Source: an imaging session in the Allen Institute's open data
# A motor cortex neuron that earns water, then peaks too late to count

For about eight minutes, one neuron in a mouse's motor cortex controlled a water spout. The more active the neuron, the faster the spout approached the mouth. The mouse collected water on 33 of 42 trials and did not miss any of the last 13. It looks like a neuron being trained.

The cell's own record is less tidy. Its spontaneous activity before the task would have moved the spout about as well. It tended to burst when the brain shifted, a sign that the animal was moving, and it shared much of its activity with its neighbours. Its strongest regular signal came at the first lick, when the spout had already arrived. It did brighten late in the session, more than the cells around it, but the change followed a single 12-second bout of intense activity and then partly faded. The session shows the raw material of neural conditioning more clearly than it shows learning.

## The circuit and the task

The cells lay 125 µm deep in primary motor cortex, in the upper part of layer 2/3, of a male mouse nearly seven months old. Excitatory neurons in this layer combine sensory and long-range input, excite one another, and drive the deeper layers that send commands out of the cortex. The mouse's genetics placed the calcium indicator GCaMP6m in excitatory cells, so that firing made them brighter. A two-photon microscope followed 23 hand-picked cells about 19 times a second. Signal sizes below are percentages of each cell's baseline brightness.

One cell was the conditioned neuron. Each trial began with the spout withdrawing and a tone sounding. Whenever the neuron was more than 20% above baseline, it could step the spout forward. Nine steps, about 6 mm, within 10 s brought the spout into reach, and a lick then released water. After a reward, the next trial waited for the neuron to fall quiet. Nearly every trial also began with a small free drop at the spout. The spout followed the neuron with a delay of 0.3 to 0.4 s, and it followed no other recorded cell as closely.

The recording holds about two and a half minutes of spontaneous activity, a first block of six trials with five rewards, and a main block of 36 trials with 28 rewards. Results come from the main block unless stated. The mouse's earlier training is unknown.

In the published study of this task (Daie and colleagues, 2026, bioRxiv preprint), conditioned neurons roughly doubled their activity within 40 trials while most neighbours changed little, and local connections changed with learning. A typical session there ran for 105 trials, so this one covers only the opening stretch, when improvement usually appeared.

## The neuron could already do the job

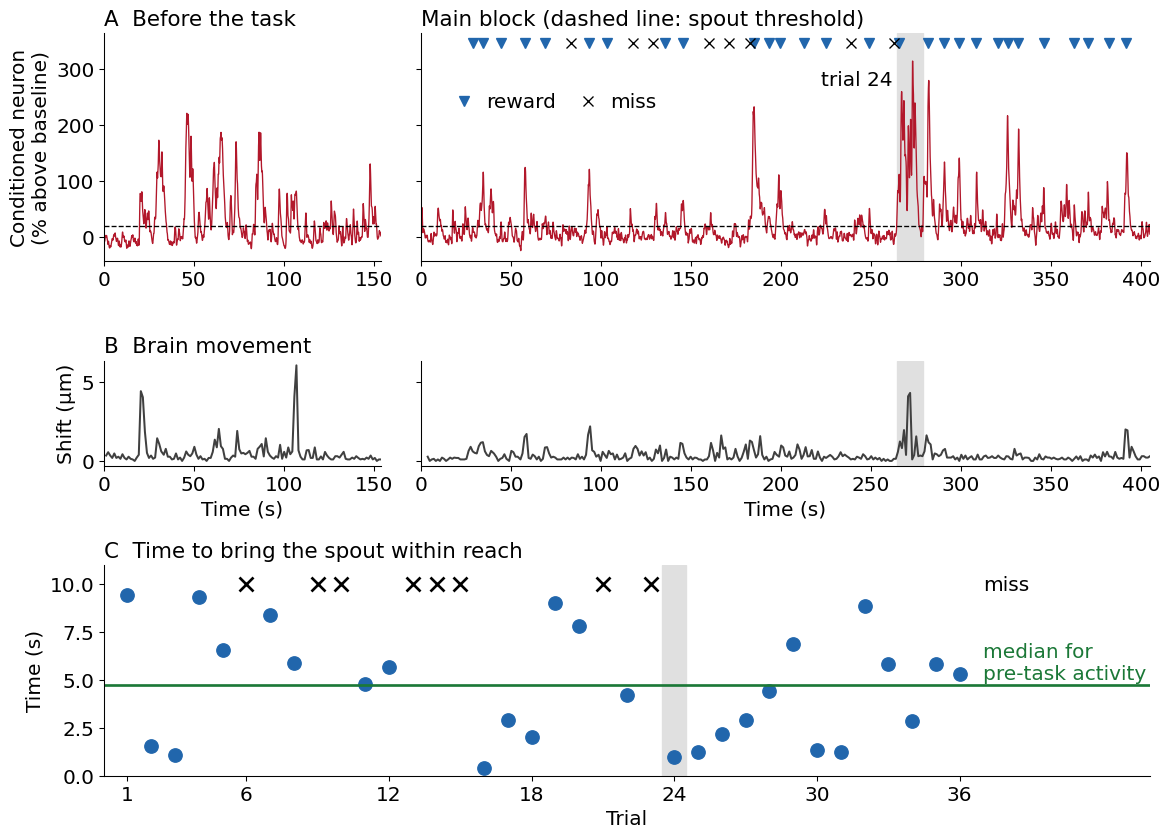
*The conditioned neuron (A), sideways movement of the brain (B), and the outcome of each trial (C). Grey marks trial 24.*

**Spontaneous activity was enough to earn most rewards.** A simple model of the spout, driven by this neuron alone, predicted the outcome of 34 of 36 trials it had not been fitted to, and their duration to within 0.4 s on average. Given the activity from before the task, the same model succeeded on 84% of attempts (plausible range 68 to 97%) in a median of 4.7 s. The real mouse succeeded on 78% in a median of 5.8 s, counting misses as 10 s. The match is partly by design, since the threshold was set during that spontaneous activity.

The neuron was in fact quieter early in the task than before it. Bursts rising more than about 50% above baseline came 8.6 times a minute beforehand, but only 2.3 times a minute during trials 1 to 23. Nor was its activity especially well timed. Starting the trials at arbitrary moments would have lengthened them by only 0.3 s, within chance (p = 0.19).

The task was forgiving because the threshold sat close to the neuron's usual level. Frame-to-frame noise was about 15% of baseline, against a threshold of 20%, so a small real rise let noise push the spout along. With that flicker smoothed away, the model completed 18 trials instead of 28. The mouse was therefore rewarded for strong bursts on some trials and for little more than a mild elevation on others, which probably makes a weak teaching signal.

**The neuron brightened abruptly, and part of the gain then faded.** On trial 24 it stayed strongly active for almost 12 s, mostly after the reward, and peaked 314% above baseline. The brain made its largest sideways movement of the block, 4.3 µm against a typical 0.2 µm, which suggests a vigorous struggle or change of posture. Before this bout the mouse had succeeded on 15 of 23 trials, in a median of 8.4 s. From then on it succeeded on all 13, in a median of 2.9 s.

In trials 26 to 36, after the bout and its immediate aftermath, the neuron's mean brightness was 14% higher than in trials 1 to 23. No other cell gained more than 7%, though one lost 12%. The neuron burst 6.6 times a minute, but 9 of those 13 bursts came within a second of reward, and rewards were now more frequent. Its floor, the level between bursts, rose by 8.5%, the largest rise of the 23. That small lift matters so close to threshold. Adding it to the early trials raised the model's successes from 15 to 21 of 23. Subtracting it from the last 13 trials still left 12 successes, so the floor was not the whole gain.

The floor stayed up, but the gain in mean brightness fell from 23% in trials 26 to 31 to 9% in the last five. Those five took a median of 5.8 s, as long as the early successes.

Is this learning? A gain concentrated in the conditioned neuron is what the published work predicts, and the late activity would have succeeded more reliably than the spontaneous activity, 98% against 84%. But the neuron's mean brightness only returned to its level before the task. Three other cells gained as much or more, 15 to 30%, in their own best two minutes. A break in success rate this sharp appears somewhere in 15% of shuffled trial orders. The brain also settled about 1 µm to one side after the bout. Shifts in that direction had not brightened the cell earlier, so displacement is an unlikely explanation, though it cannot be excluded. My guess is that the bout left the mouse in a different posture or state that gave this cell more steady drive. An increase in the cell's excitability would look the same.

## The largest signal comes with the lick

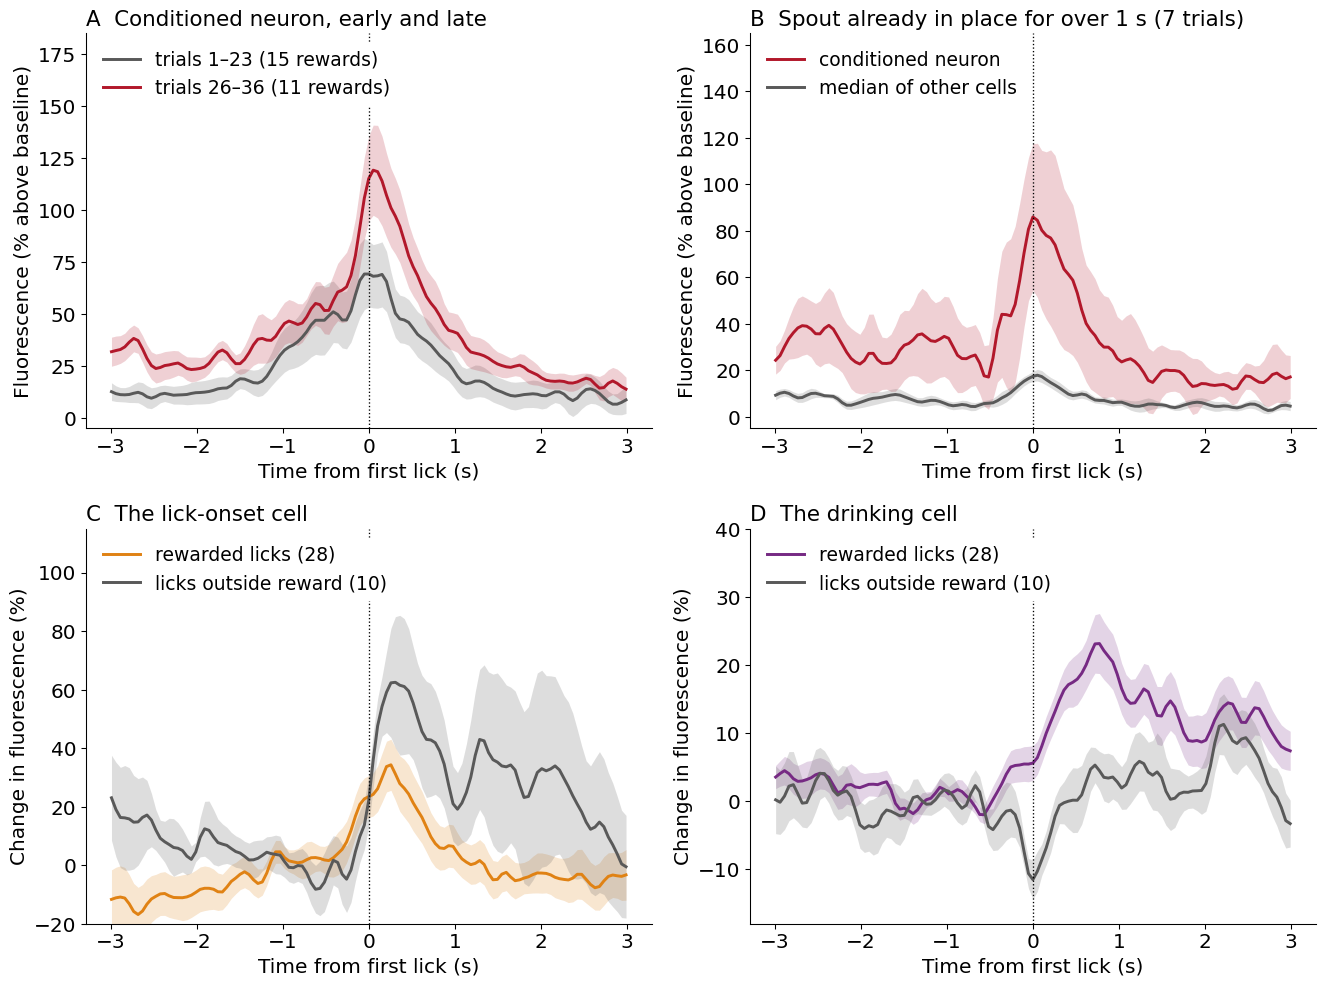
*Activity around the first lick after the spout arrived, or the first of a bout outside reward. Lines are means and bands are standard errors.*

**The conditioned neuron peaked after its work was done.** During the second that drove the spout's final steps, it averaged 42% above baseline. Around the first lick it averaged 90%, more than any other cell. On 22 of 28 rewarded trials, its highest point near the end of the trial came after the spout had arrived. On 19 it fell within 0.3 s of the first lick.

The lick usually followed the spout's arrival by only 0.3 s, so the peak might simply have been the end of the burst that moved the spout. Seven trials separate the two, because the mouse waited between 1 and 19 s before licking. The neuron rose afresh at the lick on six of them, by a median of 36% of baseline across all seven (p = 0.001 for the mean rise against arbitrary times). The typical cell rose by about 10%. The rise began before the tongue touched the spout, so the reward cannot have started it. Licking did not always bring a rise, however: at eight bouts that began before the spout arrived, the median was only 2%. The neuron may take part in a movement made to collect the water, perhaps of the forelimbs or trunk.

The rise at the rewarded lick was larger late in the block, 57% against 23% of baseline. The evidence is borderline, with p between 0.04 and 0.12 depending on the measure. If the growth is real, it occurred in activity that coincided with water but could no longer help earn it. A rule that strengthens whatever inputs are active near reward would do exactly that. This is a guess. The published study also found conditioned neurons more active after reward, but attributed it to activity lingering from the spout's approach.

**Two other cells divided the act of drinking between them.** A lick-onset cell peaked about 0.3 s after first contact, whether or not a reward followed. It rose by 26% at rewarded licks and by 45% at the ten bouts that began outside reward periods. A drinking cell came later, peaking at 0.7 s. It rose by 17% after rewarded licks and by only 4% after the others.

The drinking cell's response grew loosely with the number of licks (rank correlation 0.52, or 0.38 allowing for time in the session). It was absent on the four rewards with three licks or fewer, but also on five or six with more. It may follow consumption more than the delivery of water. The two cells probably receive different inputs, one tied to reaching for the spout and one to sustained licking or its sensory consequences. Because of the free drops, some licks outside reward may also have found water.

## The neuron belongs to an existing ensemble

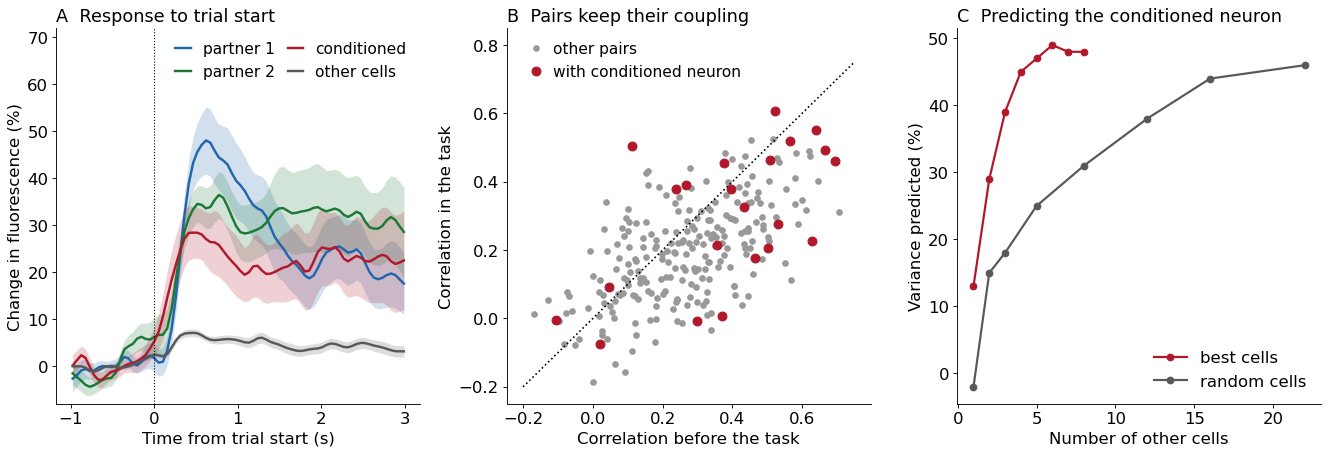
*Responses to the start of a trial (A), correlations of all 253 pairs of cells (B), and prediction of the conditioned neuron in stretches of time not used for fitting (C).*

**Three cells carried most of the response to a new trial.** Sixteen of the 23 cells brightened reliably in the first second, typically by about 8%. Much of that is probably a common glow from surrounding axons and dendrites, which these measurements include. Three cells stood well above it on average. The conditioned neuron rose by 25% and two partner cells by 40% and 32%. With the common signal subtracted, they still rose by 18%, 33% and 25%, and no other cell exceeded 4%. The conditioned neuron was the least dependable, with a median rise of only 13%, against 38% and 27% for its partners.

All three reached half their response within about 0.3 s of the spout beginning to withdraw. The partners responded as strongly after misses as after rewards, so this was not merely a rebound from drinking. Sound, whisker contact and a small orienting movement are all possible causes. One partner alone distinguished the start of a trial from the moment before it with 80% accuracy. All 23 together did no better, at 79%, and five random cells reached 71%.

This ready-made response would seem an obvious thing for learning to amplify, since it comes just when activity starts to count. It did not grow. In the conditioned neuron it was 23% in early trials and 19% in late ones.

**The group was in place before any reward, and it followed brain movement.** One shared fluctuation accounted for 27% of the cells' variance in the task and 34% beforehand, against 8% expected for independent cells. Pairs that were correlated before the task tended to remain so, and the two patterns agreed with a correlation of 0.60. That agreement fell to 0.26 once the common signal was removed, so much of the stable structure lies in how strongly each cell follows the crowd.

The conditioned neuron was among the three most strongly coupled cells in both periods. Its correlations with its two partners were 0.49 and 0.61, or 0.20 and 0.46 without the common signal. Four well-chosen neighbours predicted 45% of its variance, as much as all 22 together, whereas five random ones predicted 25%. A prediction built entirely from activity before the task tracked it equally well early and late (correlations 0.64 and 0.63). Its late gain thus sat on top of largely unchanged coupling. One pairing did stand out: its correlation with the lick-onset cell rose from 0.11 to 0.51 in the task, or 0.38 without trial 24. It was about as strong away from licking, so shared licking does not explain it.

Body movement, or the arousal that comes with it, is the likely source of the shared drive. The neuron's activity correlated with shifts of the brain at 0.51 before the task and 0.30 during it, beyond chance in both. During the largest tenth of shifts in the task, it and one partner were brighter by 42% of baseline, against 7% for the typical cell. Three quarters of those shifts came around licking; away from licking the correlation was 0.20. The bursts are unlikely to be mere image displacement. They fell to half in about 0.5 s, as calcium signals do, and brain position explained only 13% of the neuron's variance in the task, though 35% beforehand. The mouse may have driven the spout by fidgeting, but brain movement is only an indirect witness to that.

## Cells outside the ensemble

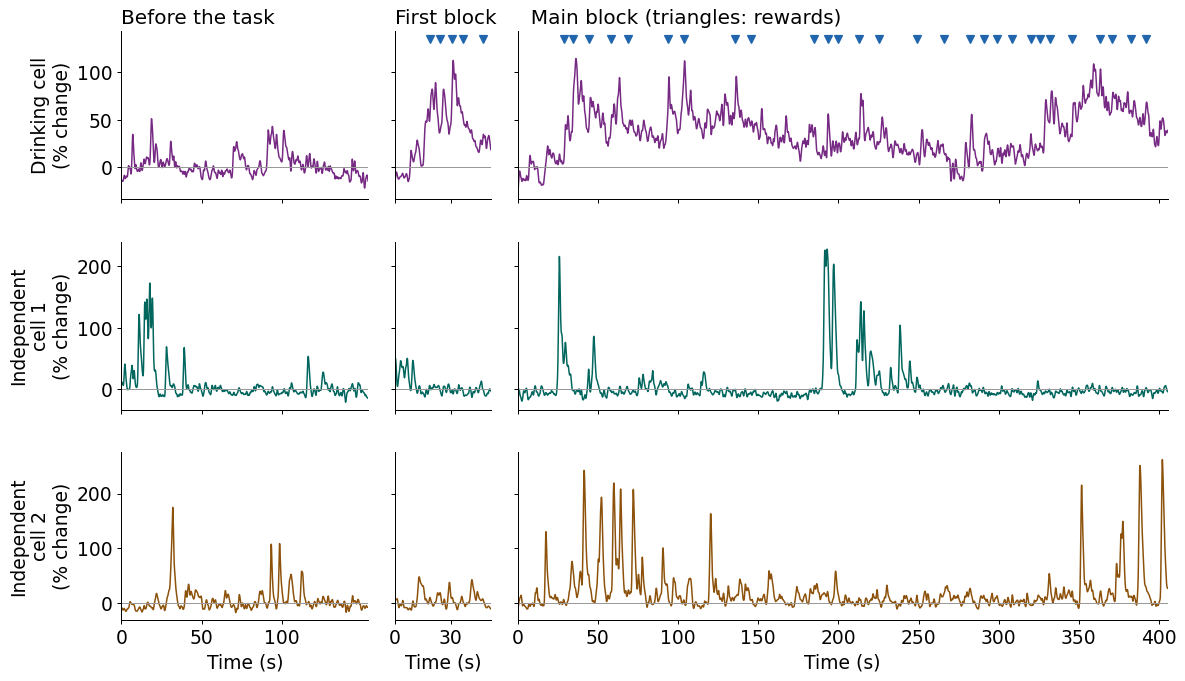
*Three cells that barely followed the population in the task, shown relative to their usual level before it.*

**Some cells changed over minutes.** The drinking cell was almost uncorrelated with the population (0.06), and its brief responses rode on a much slower signal. It averaged 38% brighter after the first reward of the first block than before it. It fell back during the one-minute pause, then did the same in the main block, rising by 40%. No other cell in that block gained more than 15%.

Continued scanning before the task produced no such climb, and the brain's sideways position barely changed across the main block's first reward. Yet the signal was not a simple tally of water. It began to rise before the first lick, sagged in the middle of the block, and returned near the end. By then some contacts with the spout lasted half a second or more, ten times the usual, so late licks may be undercounted. The signal may reflect sustained firing under a slowly varying input related to engagement or posture. A quarter of its variance went with brain position, so some of it could be mechanical.

Two more cells, with population correlations of 0.11 and 0.17, were active in long episodes. One produced 10 of its 13 large events during trials 17 to 22. The other, which had followed the population before the task (0.48), produced 18 of its 21 during the first seven and last six trials. Neither exceeded the common response to a new trial. Strongly and weakly coupled neurons are known to coexist in rat motor cortex (Kells and colleagues, 2019, Nature Communications), although there it was the weakly coupled ones that followed body movement. These two cells also give a warning: a neuron here could switch its activity on or off for a minute or more with no reward depending on it.

**Reward was followed by quiet, with no clear suppression.** Between 2 and 3.5 s after reward, seven cells fell reliably below their session average, the two partners by 13% and 15% of baseline. That average includes their bursts, however. Compared with quiet waiting in the middle of a trial, 12 of the 23 cells were lower and 11 higher, as chance would give. The simplest account is that the ensemble loses its excitatory drive once the mouse settles. Calcium signals reveal inhibition poorly in cells that are already nearly silent, so active suppression remains possible.

## What the session suggests

In this one mouse, the spout was attached to a strongly coupled member of a group that became active at the start of trials, around movements and as the mouse collected water. That existing repertoire was enough to earn most of the rewards. On top of it came a partly transient gain in the conditioned neuron, made of a higher floor and more bursts, most of them around reward.

Whether reward caused the gain cannot be settled in 36 trials, particularly when unrewarded neighbours changed as much over minutes. If it did, the first step of conditioning here was to increase a neuron's activity broadly, including at moments when it was of no use, without yet tying it more tightly to the start of the trial.

